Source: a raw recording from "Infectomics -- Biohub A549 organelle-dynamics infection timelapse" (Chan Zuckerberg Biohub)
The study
Live human lung adenocarcinoma A549 cells carrying fluorescent reporters are filmed over time on Mantis, a combined label-free and light-sheet microscope, in three conditions: uninfected, dengue virus (MOI 5) and Zika virus (MOI 5), with 81 fields per condition.

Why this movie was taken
It is one field of the uninfected control (well B2; no virus or vehicle added), recorded as a baseline for the infected wells. It was not chosen for what it shows and may be uneventful. Left: fluorescence, green = CAAX-mScarlet (plasma membrane), magenta = H2B-IFP (nucleus). Right: label-free phase of the same field, a single plane. No channel reports infection. 11 frames, 120 min apart, from 5 h to 25 h after the other wells were infected (taking the archive's 'hours post perturbation' as the first frame); 0.260 µm per pixel; no printed clock or scale bar. The fluorescence is a projection that may not span the cells' whole depth, shown with gamma 0.7 and fixed contrast; the brightest parts can saturate. Bleaching, drift and focus are uncorrected. Events shorter than 2 h can be missed, and fields of one well can overlap.

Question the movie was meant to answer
Without virus, what do the cells' membranes, nuclei, shape, number and position do over these 20 h, if anything changes?

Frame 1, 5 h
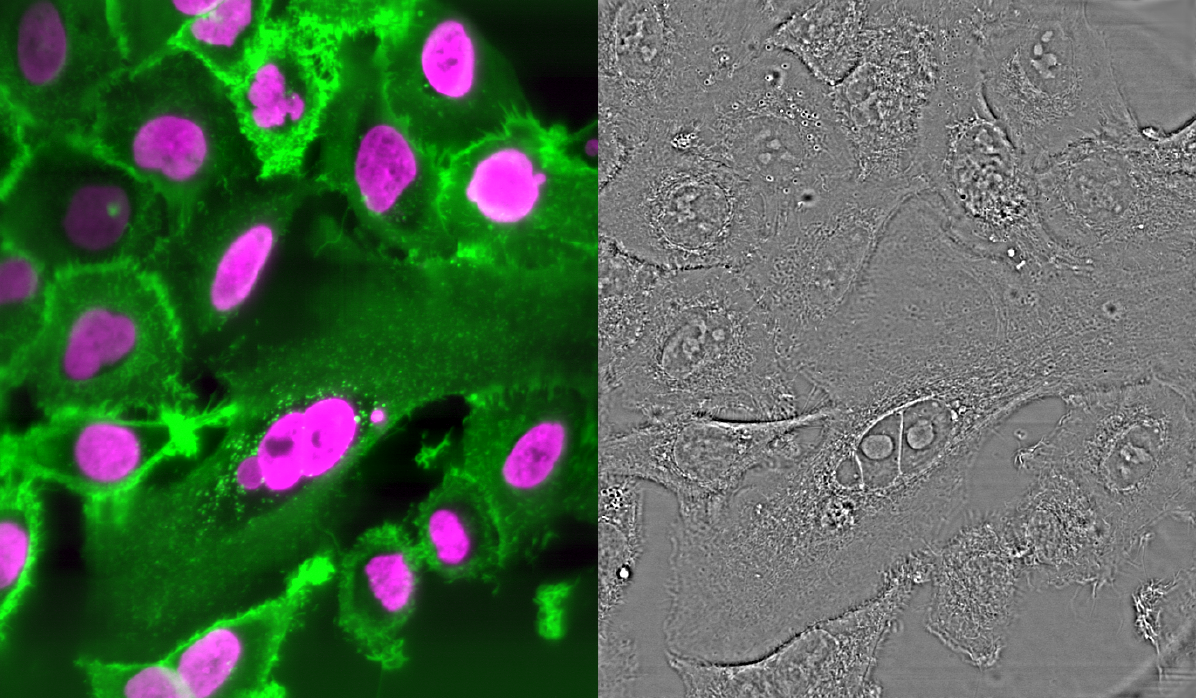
These are A549 cells, an epithelial line from a lung adenocarcinoma, which adhere, crawl on lamellipodia and normally divide about once a day. mScarlet carries a CAAX motif whose lipid tail anchors it to the inner plasma membrane, with some on endosomal membranes; H2B-IFP is built into nucleosomes and reports chromatin. With no virus added, this field asks how much the cells move, divide, change shape or die on their own, the baseline for judging dengue and Zika effects.

At 5 h the cells form a loose, incomplete monolayer, with bare substrate still available to spread into. Nearly all are in interphase: their nuclei have smooth outlines, phase shows nucleoli, and no chromosomes are condensed into a plate. CAAX marks fringes of filopodia and retraction fibres at many edges.

The cells are strikingly unequal. One giant, thinly spread cell holds two large nuclei pressed together, a smaller nuclear body and a separate micronucleus-like one, ringed by CAAX-positive puncta, probably endosomes or lysosomes. Failed cytokinesis with chromosome missegregation is a likely origin, though cell fusion could also explain it. Near the top, a strongly CAAX-labelled, ruffled cell has a lobed, fragmented-looking nucleus; whether it is dying or merely aberrant cannot yet be told. Such defects arise here without infection.

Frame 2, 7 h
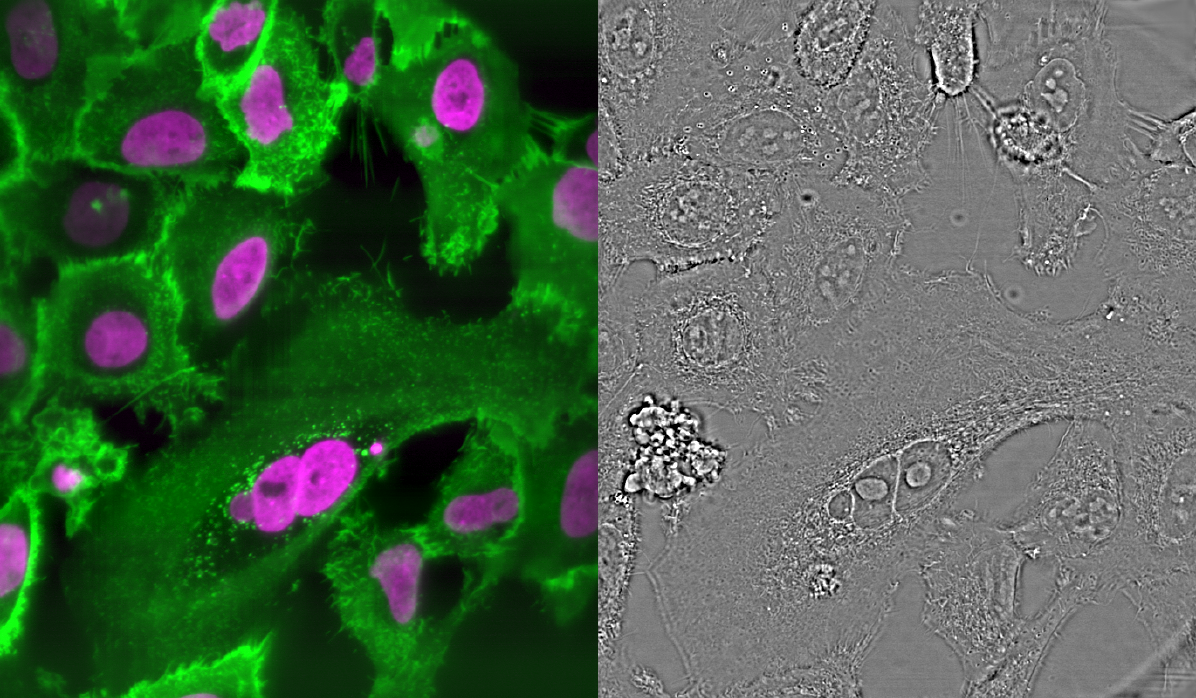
Ordinary crawling is already rearranging the layer, and two spread cells have probably lost their flat shape without any virus. Beside the giant cell, a cell that was spread with an intact nucleus at 5 h is probably the one now collapsed into a cluster of blebs around a small, bright H2B patch. Apoptosis would look like this, since caspases drive actomyosin blebbing and chromatin condensation, but so would transient contractile blebbing with the nucleus lifted partly out of the imaged depth. One frame cannot show death.

Above the giant cell, a gap has opened. The granular cell that filled it has probably rounded up, because a refractile granular body with a small H2B spot lies about 13 µm from its former nucleus. A tapered cell at the top, still tethered by long CAAX-positive retraction fibres, has also pulled back and could instead be that cell. Another cell pushes a ruffled lobe into the space.

The giant cell's nuclei and micronucleus-like body moved together by about 10 µm while the cell stayed spread, so it looks viable. The cell with the lobed nucleus, if traced correctly, now has one smoother nucleus and is still spread, which argues against my earlier suggestion that it might be dying. No mitotic figures are visible.

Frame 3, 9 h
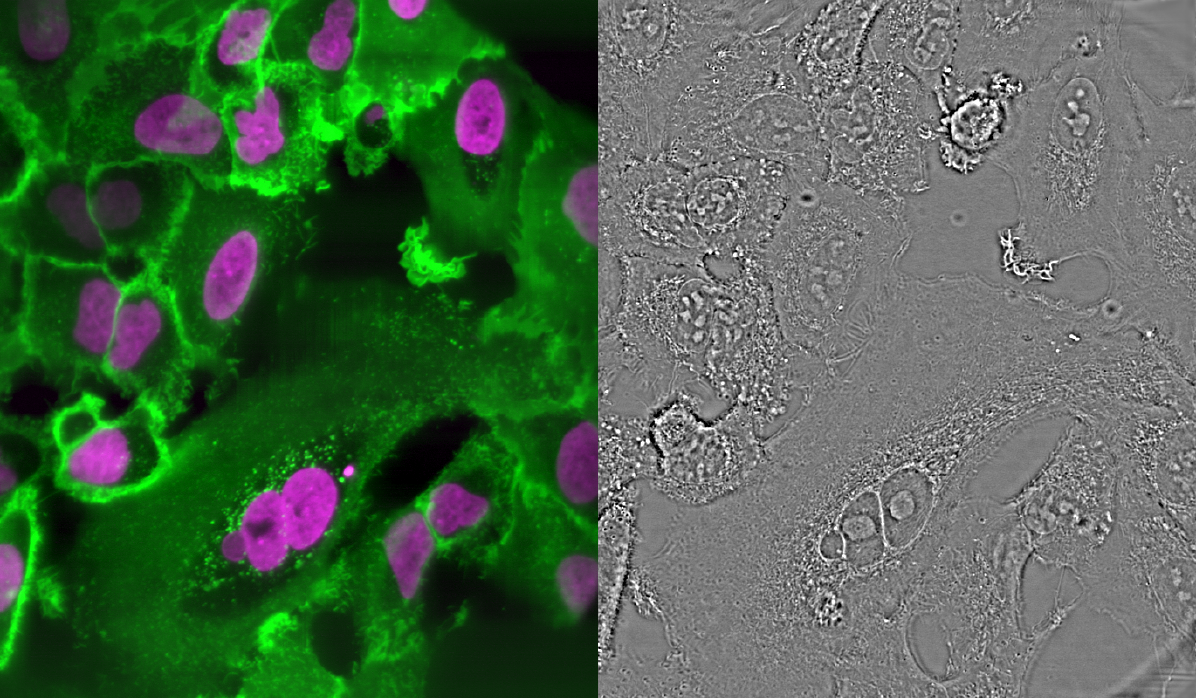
Two cells at the left have probably divided between frames. Each had one nucleus at 7 h; each place now holds two nuclei of matching H2B level, one pair dim and one brighter, with a CAAX-marked boundary between partners. The dim pair's nuclei match within a few percent and together carry about as much H2B signal as the single nucleus did. That fits mitosis, cytokinesis and respreading in under 2 h, which would be quick. No condensed chromosomes were caught, so a neighbour crawling in could explain either pair.

The cell that had collapsed into blebs has probably survived. A large, intact nucleus, again among the brightest nearby, and a thick CAAX cortex occupy its place, with a rounded protrusion or vacuole. Transient blebbing followed by respreading explains this best, though a neighbour could have moved over its remains.

In the gap above the giant cell, the ruffled lobe has withdrawn, leaving folded CAAX membrane, probably adhesive remnants. The rounded granular body has shifted about 14 µm across the gap and shows little H2B, so it could be a detached living cell or a dying one. The ruffled cell's nucleus, if correctly traced, is lobed again, suggesting reversible deformation. The giant cell stays spread, its nuclei again shifted together by about 10 µm.

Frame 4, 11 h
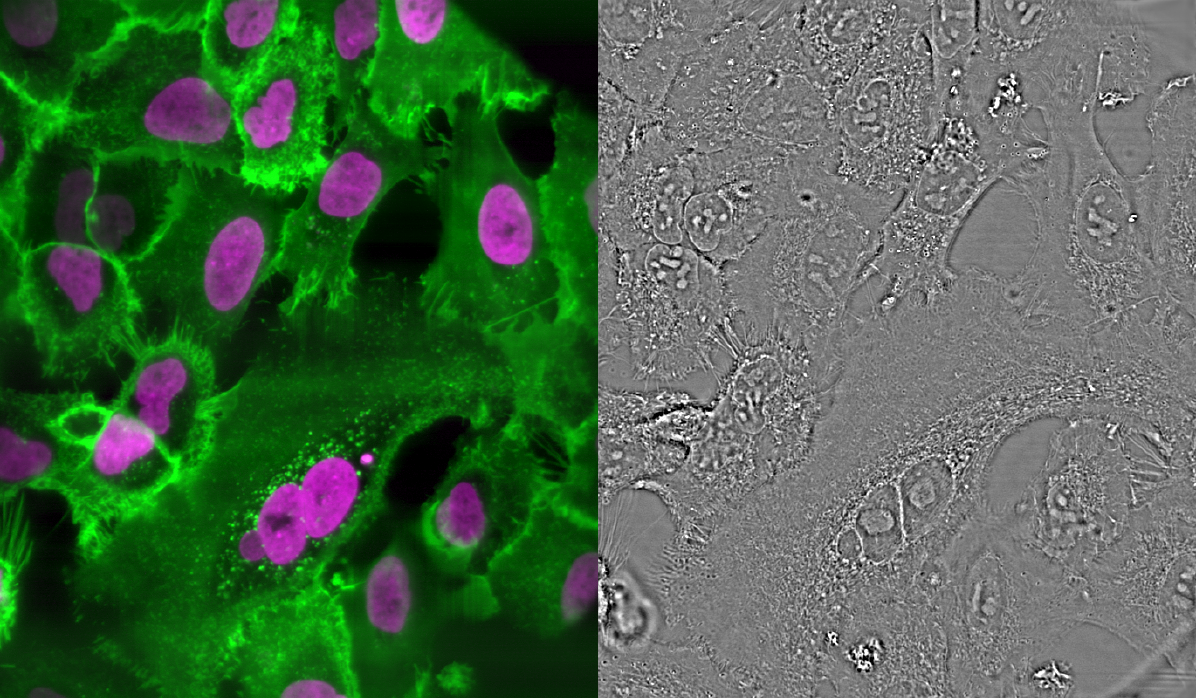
The rounded granular cell in the gap above the giant cell has probably respread. At 9 h it showed only a sliver of H2B; now a flat cell with a full, smooth nucleus lies beside that site, keeps a mass of granules next to the nucleus, and pushes a CAAX-rich, ragged leading edge into the gap. The nearby nuclei above can still be accounted for, so an incoming neighbour is less likely, though possible. Its weak H2B earlier may mean its nucleus sat above the imaged depth. Rounding here was therefore probably a reversible loss of adhesion, a caution when scoring rounded cells as virus-killed.

The neighbour across the gap has resumed its advance, its nucleus moving about 29 µm toward the giant cell, and both cells are narrowing the opening. The folded membrane remnant has gone from there.

At the lower left edge, a spread cell with a smooth nucleus has pulled back, leaving long retraction fibres and a refractile dome at the border. Mitotic rounding is possible, but its chromatin is mostly out of view.

The brighter putative daughters have probably separated, one now indented and lying against the formerly blebbed cell, whose intact nucleus favours survival. The dim pair remains together, and the giant cell stays spread.

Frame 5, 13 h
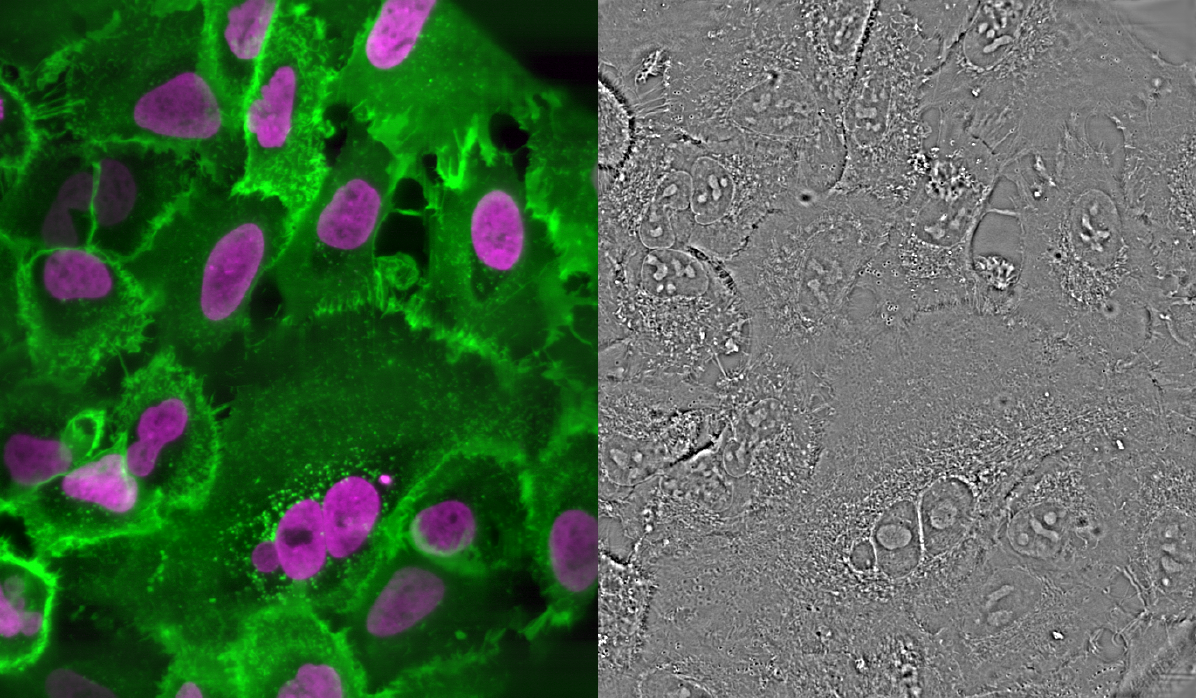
The layer is closing its gaps by spreading and crawling. The cell right of the giant cell has extended a broad lamella with an arched CAAX-rich front over the bare patch between them, and its nucleus has come closer to the giant cell. Free edges probably advance by Rac-driven actin assembly until neighbours meet.

At the lower left edge, the cell that had pulled back at 11 h has respread, but a cluster of several H2B lobes now replaces the smooth nucleus seen before. A mitosis that failed to segregate chromosomes or complete cytokinesis would explain this; in other cells, mitotic slippage gives strongly deformed nuclei [PMC13672370]. The division itself was not seen, and another cell could have entered.

Above the giant cell, the opening has shrunk to a small hole crossed by thin membrane strands. It holds a granular, CAAX-lined body without visible H2B, probably debris, because the respread cell with its full nucleus and granules is still beside it.

The giant cell's two nuclei and smaller bodies shifted together by about 7 µm, as expected in shared cytoplasm. To its left, the indented nucleus is now dumbbell-shaped, probably squeezed by crowding, since its H2B stays evenly spread rather than condensed. The formerly blebbed cell keeps its intact nucleus and vacuole-like ring.

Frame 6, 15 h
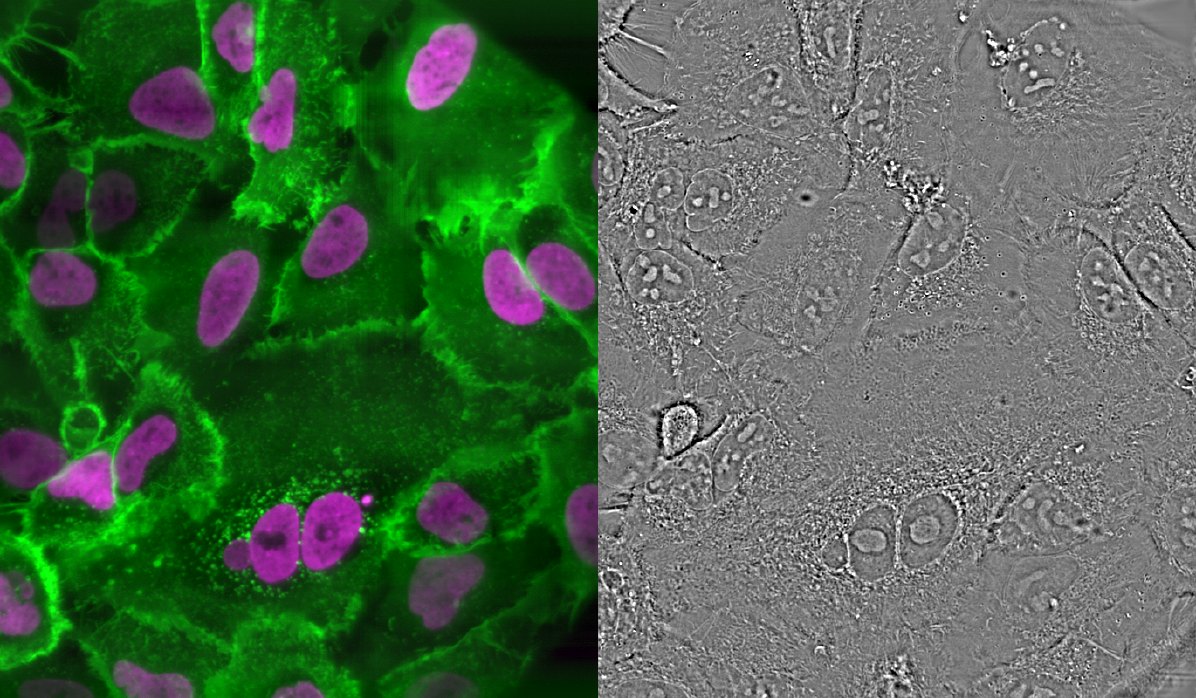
The layer has sealed the hole above the giant cell: the flanking cells have spread until their edges abut along a ragged, CAAX-rich border, with overlap possible. The granular body is gone from there; it may have been displaced or engulfed.

To the right, a nucleus with dimmer H2B now presses against one that was alone, flattening its facing side across a CAAX-marked boundary. I favour a neighbour crawling in from outside the field, because both nuclei are full-sized and differ in H2B, unlike fresh daughters.

Division is more plausible at the upper left edge, where a rounded cell at 13 h has given way to spread cells with two nuclei, though the field edge hides the evidence.

The dumbbell nucleus has relaxed to a bean shape, supporting reversible squeezing. The nearby ring, which I called vacuole-like, is now a discrete rounded body without H2B between cells, more like a bleb or debris. The giant cell's nuclei again shifted together, by about 5 µm.

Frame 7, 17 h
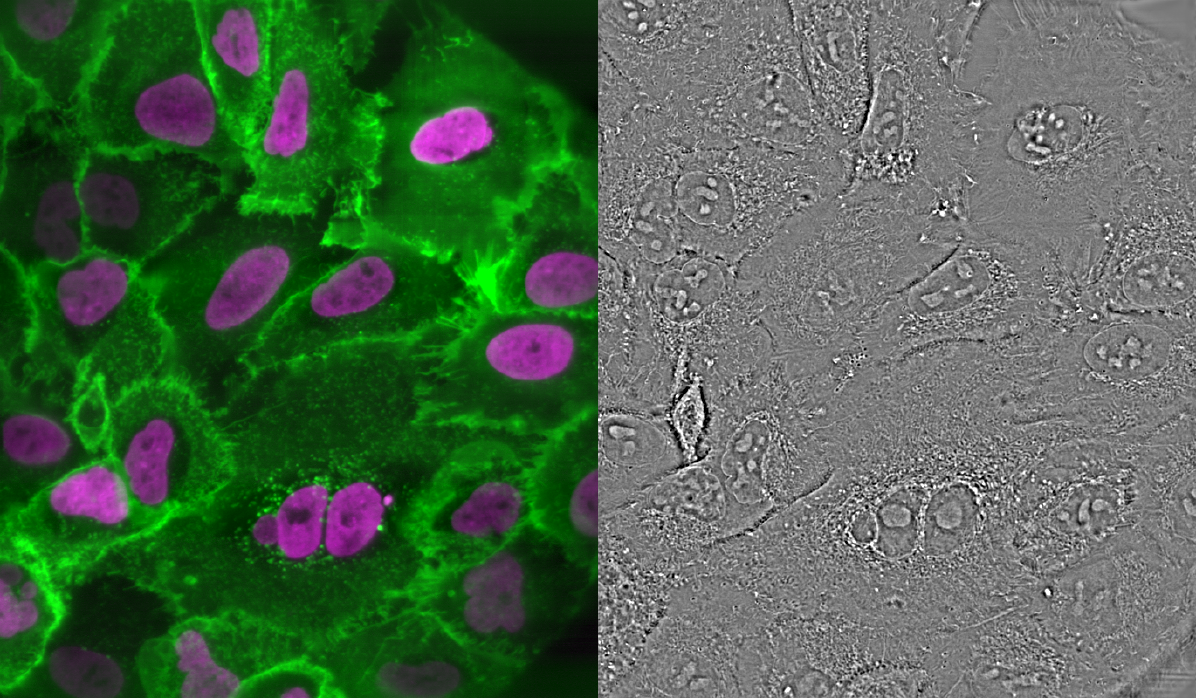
The monolayer is still rearranging by crawling, with no visible division or death. On the right, the two pressed nuclei have moved apart: the one with brighter H2B moved about 17 µm toward the giant cell's level, and this formerly flattened nucleus is now a smooth oval. That recovery supports squeezing by the neighbour rather than damage. The CAAX boundary between the cells swung with them, so they probably slid past each other.

The cell above has moved its nucleus about 18 µm toward this pair, while its CAAX-rich front spread toward the cells above the giant cell. Spiky bundles where these cells meet are probably filopodia or retraction fibres left as edges shift. Its H2B looks brighter in a smaller outline, but without condensed chromosomes, so reshaping is likelier than mitosis.

The ring-like body at the left is now a spindle stretched between cells, still without H2B; I would now favour a tethered cell fragment over loose debris. The giant cell's nuclei again shifted together, by roughly 7 µm.

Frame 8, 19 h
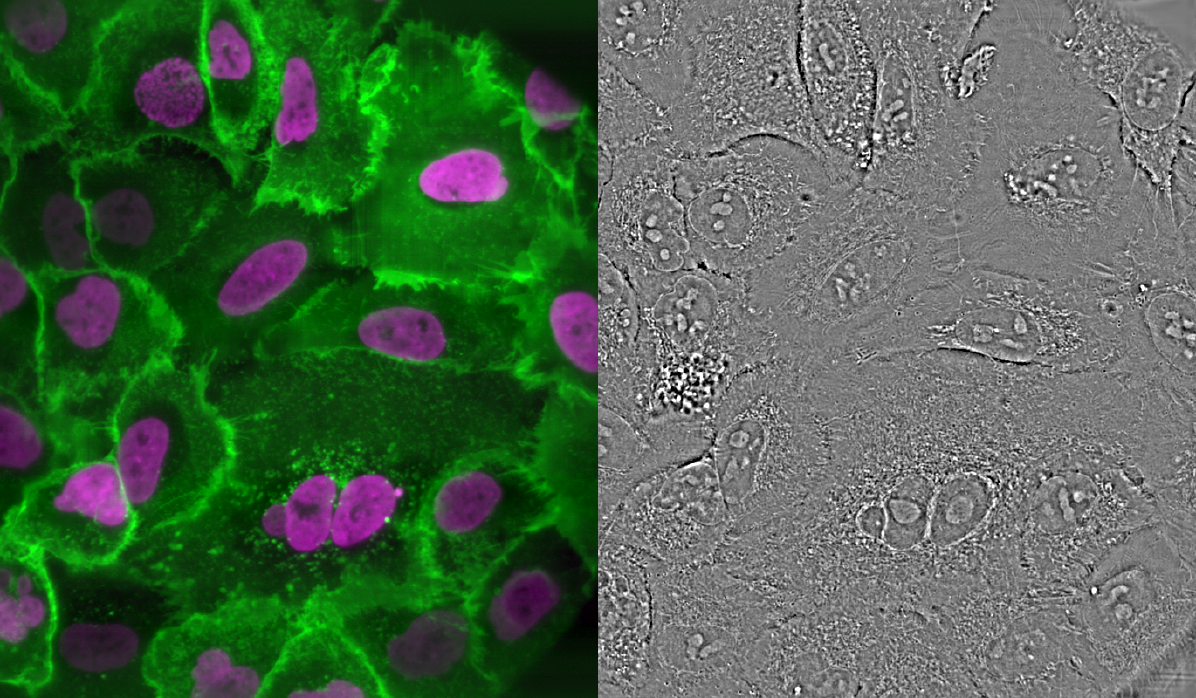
The cell at the upper left may be entering mitosis. Its smooth nucleus at 17 h is now smaller and rounder with coarsely speckled H2B, and phase no longer clearly shows its nucleoli. That fits prophase, when condensin and CDK1 compact chromatin and nucleoli disassemble. The cell has not rounded up, so a stressed interphase nucleus or a focal shift remains possible.

On the right, cells keep exchanging places. The bright-H2B cell has moved its nucleus about 11 µm toward the giant cell behind a ruffled, CAAX-rich front, while the neighbour ahead moved its nucleus roughly 18 µm toward the right-hand cells. Of the two nuclei once pressed together, only one remains in view, shifted outward. Another nucleus has appeared at the upper right, probably by crawling in.

The spindle-shaped fragment at the left is gone, with coarse refractile granules near its place. It may have broken down or been engulfed, making a lasting tether less likely. The giant cell changed little.

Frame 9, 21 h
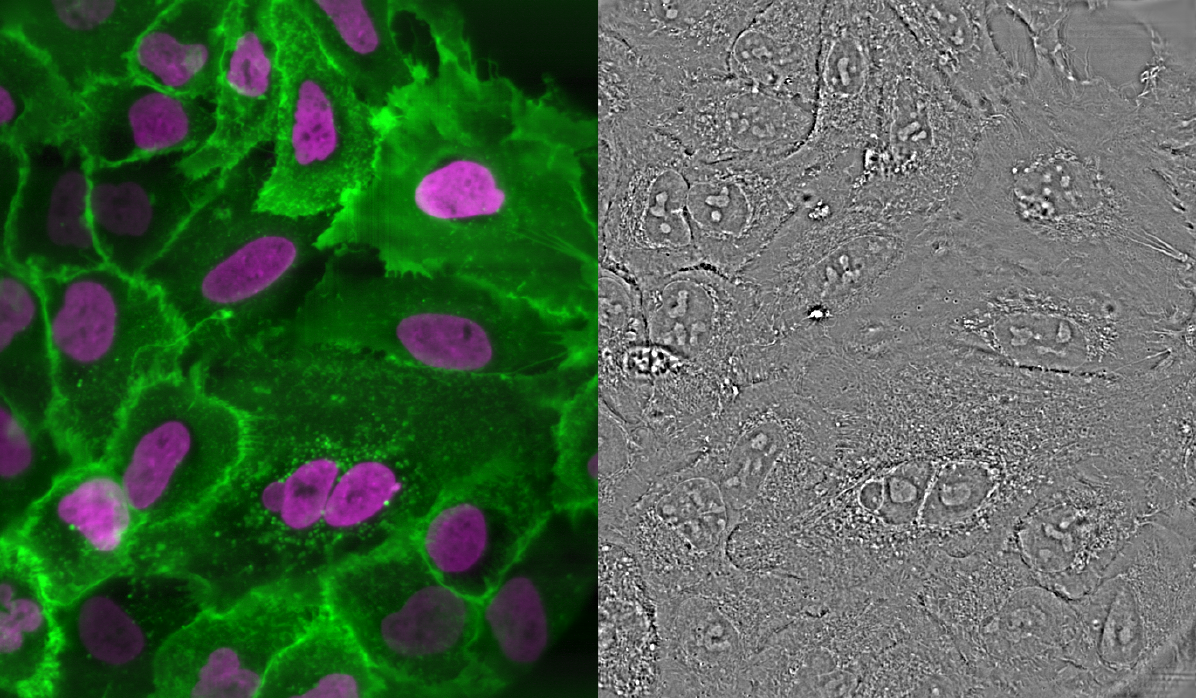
The cell at the upper left has probably divided, which strengthens my prophase reading at 19 h. Its single, speckled nucleus has been replaced by two smaller ones with matching H2B levels, lying close together. Phase again shows nucleoli, at least in the upper one, as expected once daughter chromatin decondenses and rRNA synthesis restarts. Metaphase and cytokinesis fell between frames, so a neighbour crawling in remains possible.

On the right, the bright-H2B cell has pushed a jagged, CAAX-rich lobe against the cells above the giant cell. The neighbour below has withdrawn its left end while its nucleus moved about 10 µm right, reopening a small gap, so closure of this layer is reversible. The nuclei at the upper right and right edge have left or nearly left view, and stretched strands in phase, probably retraction fibres, now border open space at the upper right.

The granular debris at the left is more compact, fitting clearance or dispersal. The giant cell's nuclei again shifted together, by about 4 µm.

